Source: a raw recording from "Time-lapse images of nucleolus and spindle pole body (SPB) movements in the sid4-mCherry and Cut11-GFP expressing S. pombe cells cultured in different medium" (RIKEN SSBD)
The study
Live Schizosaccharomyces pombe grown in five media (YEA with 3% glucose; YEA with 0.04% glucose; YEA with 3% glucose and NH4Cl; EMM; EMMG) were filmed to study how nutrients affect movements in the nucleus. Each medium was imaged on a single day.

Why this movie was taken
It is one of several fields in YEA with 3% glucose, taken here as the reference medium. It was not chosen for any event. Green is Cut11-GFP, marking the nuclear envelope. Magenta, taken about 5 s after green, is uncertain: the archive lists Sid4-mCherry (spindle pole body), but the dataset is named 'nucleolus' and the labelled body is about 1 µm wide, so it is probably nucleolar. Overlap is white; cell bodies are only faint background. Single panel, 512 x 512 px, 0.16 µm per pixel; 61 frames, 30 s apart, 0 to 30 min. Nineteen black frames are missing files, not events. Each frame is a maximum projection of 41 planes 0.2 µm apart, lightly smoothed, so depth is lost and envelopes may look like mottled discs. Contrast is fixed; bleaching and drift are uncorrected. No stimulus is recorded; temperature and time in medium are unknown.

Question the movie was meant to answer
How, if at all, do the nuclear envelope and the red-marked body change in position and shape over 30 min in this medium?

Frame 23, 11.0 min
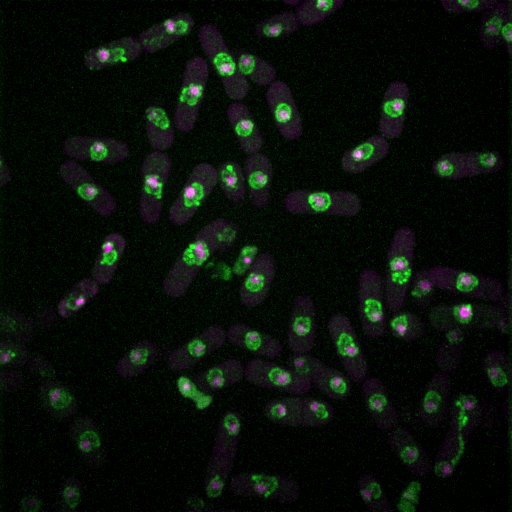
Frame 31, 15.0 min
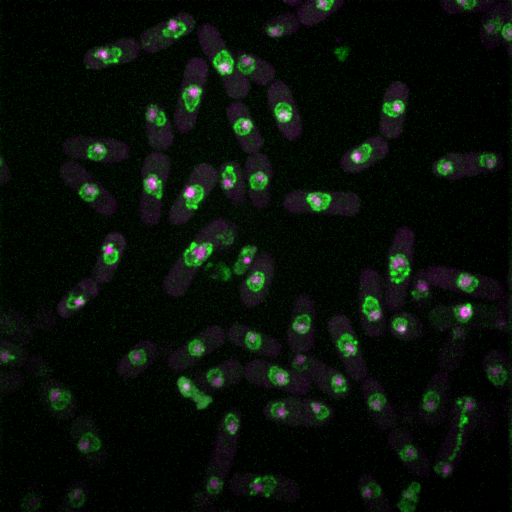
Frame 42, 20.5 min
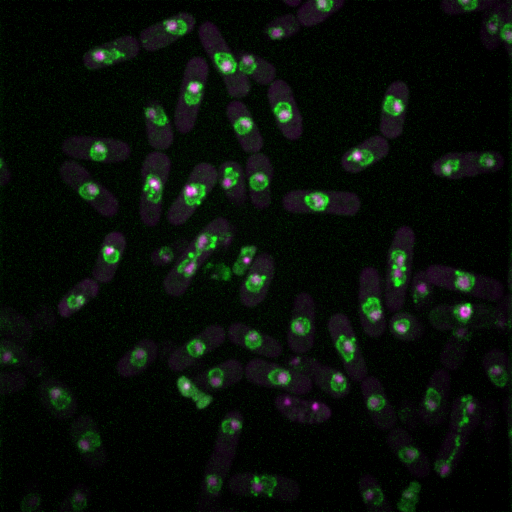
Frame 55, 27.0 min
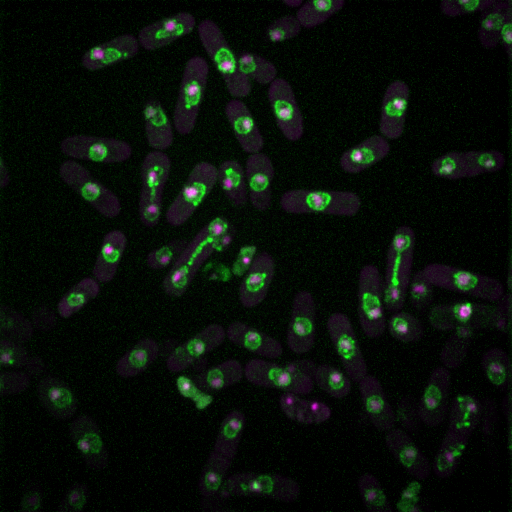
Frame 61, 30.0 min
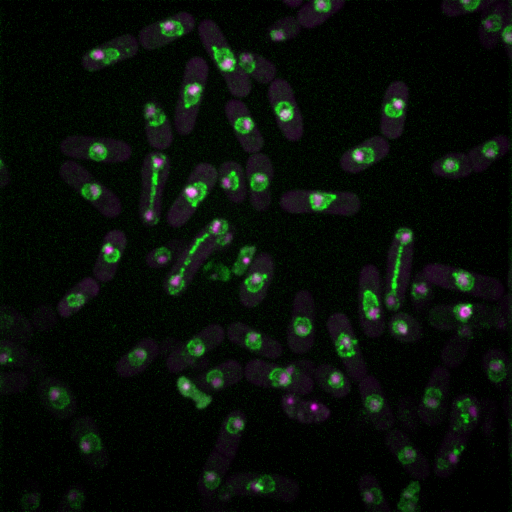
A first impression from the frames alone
Cut11 gathers into coarse perinuclear puncta several minutes before anaphase. Seen: the envelope in each of the three late-dividing cells turns from fairly smooth to coarsely beaded before the marked body stretches. This is visible from about 9-12 min in the centre-left and centre-right cells (stretching about 17-18.5 min) and from about 18 min in the left cell (column by 24 min). The lower-right cell already has puncta around its stretched body at 0 min. Most rounder neighbours stay smooth. Inference: pores or pore-rich surplus membrane cluster before mitosis, perhaps as a reserve for the anaphase envelope. Known: Cut11 also goes to spindle pole bodies in mitosis, but that would give one or two foci, not many. Puncta are not sufficient: a bottom-edge cell has them throughout and does not divide here. A lower centre-right cell gains similar puncta late and would be predicted to divide next.

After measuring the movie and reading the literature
Nuclear pore protein gathers into spots before division
In 10 of 11 dividing fission yeast cells in rich medium, a nuclear pore protein that had been spread fairly evenly around the nucleus became concentrated in bright spots some minutes before the nucleus stretched, more than in most non-dividing neighbours.

Three things could not be tested: whether the spots are pores (no second pore protein or membrane marker), whether they form before or within mitosis (no spindle marker), and their depth (only projections). The onset rule was not run on controls.

The observation itself holds. In the three cells named, the Cut11-GFP envelope becomes coarsely beaded before the nucleus stretches. Spot contrast rose from 0.24-0.26 to 0.30-0.31; none of 35 non-dividing neighbours rose as much, although two matched the left cell on a second measure. Adding two fields of the same medium, contrast rose in 11 of 11 cells, and strong foci exceeded the control 95th percentile in 10 of 11. The rise was detected 4.5-12 min before elongation, median 8, perhaps 1-2 min less. At a looser threshold foci rise in only 8 of 11, and total peak number hardly changes: spots brighten more than they multiply.

Cell length alone does not explain it. Twenty-nine long non-dividers reach at most 0.29 in their most beaded window; 8 of 10 dividers exceed this. Two beaded non-dividers were left out by hand, one of them the bottom-edge cell (up to 0.42), and some shorter non-dividers overlap dividers. So beading is associated with division but neither specific nor sufficient. The predicted next divider is beaded by 27 min, but the movie ends too soon.

Redistribution is partly supported. The brightest pixels gain in 10 of 10 cells, and the dimmer envelope falls below controls on both percentiles in 6 of 10, but the nuclear total rises over controls in 9 of 11. Clustered pores, membrane folds and added protein all remain possible. Two spindle pole bodies cannot supply the 3-4 strong foci in 8 cells, but could in the other 3. The maximum projection could exaggerate spots if dividing nuclei change shape; identically processed neighbours do not show the rise.

'Before mitosis' is not established: Cut11-GFP is reported at spindle poles for about 12.5 min in normal mitosis (PMC4813296), so the lead may lie within early mitosis. The membrane reserve is untested.

In minimal medium one of two cells showed nothing and one a small rise, so nothing is claimed beyond rich medium.

No source paper was found. The nearest result is PMC8967992: in nem1 mutants, pore clustering worsens as nuclei prepare to divide, and clusters enter the bridge. What may be new is the timing, in 11 cells of a strain listed with tags only, against same-frame neighbours. It is a modest extension of a known kind.

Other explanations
1. Cut11 at the two spindle pole bodies only. For: known mitotic site; in 3 of 11 cells strong foci average only 1.5-2.2, which two SPBs could supply. Against: 8 of 11 average 3.2-4.4, and more are visible in several. As sole cause 0.1; as contributor likely.
2. Surplus membrane folds or flares, bright from stacked envelope. For: some spots protrude and later sit on bridge and poles; total rises in 9 of 11; CDK inactivates lipin in mitosis (PMC4728079). Against: dimmer envelope falls below controls on both percentiles in 6 of 10. 0.3, may coexist with pore clustering.
3. Long-cell effect. Against: 29 long non-dividers at or below 0.290. For: two hand-excluded beaded non-dividers, one of which may be about to divide. 0.07.
4. Projection, smoothing, noise, bleaching, focus. The maximum projection overlays upper and lower envelope and keeps the brightest, so a change of nuclear shape or rotation peculiar to dividers could add apparent spots; smoothing merges neighbouring pores. Same-processing, same-frame controls change about 0, and discrete spots persist over successive frames, so it is unlikely to create the effect alone: 0.05.
5. Imaging stress, tagging or strain. For: permanently beaded interphase cells; clustering is a mutant phenotype. Could exaggerate the effect: 0.25, not exclusive.
6. Medium. EMM: one none (9 min of history), one weak; too few to tell.

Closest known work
PMC8967992 (opened): nearest. Imaging of S. pombe pores; in nem1-delta 'NPC clustering became more severe as nuclei prepared to divide', with clusters often enriched in the anaphase bridge; in nup132-delta clusters coalesce near SPBs in mitosis. Its discussion allows cell-cycle changes promoting unresolved clusters and cites more clustering in budding yeast mitosis (Winey 1997, not opened). Same: clusters worsen before division and enter the bridge. Differs: mutants and Nsp1-mCh; the passages read do not describe wild-type clustering before division nor time it to elongation. Its Fig 3E includes a wild-type time-lapse that may show this; figure not seen. Left as possibly new: the timing in 11 cells of a strain listed without such mutations, against same-frame neighbours.
PMC4813296 (opened): Cut11-GFP at SPB for 12.5 min in control mitosis; multiple puncta not mentioned in passages read.
PMC4728079 (opened): CDK inactivates lipin Ned1 for envelope expansion; a possible mechanism.
PMC11148042 (opened): pore disassembly in anaphase midregion; later stage.
PMC12714134 (opened), PMC7619396 (opened), PMC6037054 (opened): no such puncta in passages read.

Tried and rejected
Peak count per nucleus: not discriminating; spot strength was then used, so the measure was chosen after seeing that. First control script failed on an empty window, rerun. Watershed length was wrong for touching cells (centre-left 2.0 um, centre-right 7.7 um), so dividers were not individually length-matched. No separable red SPB dot to date mitotic entry. 0.04% glucose movie: saturated round cells, no division. 10 of 184 non-dividing tracks rose by more than 0.05: they include edge, dim or damaged nuclei; one, field8 cell 40, beaded from about frame 42 and slightly elongated at the end, may be next to divide and was not counted.

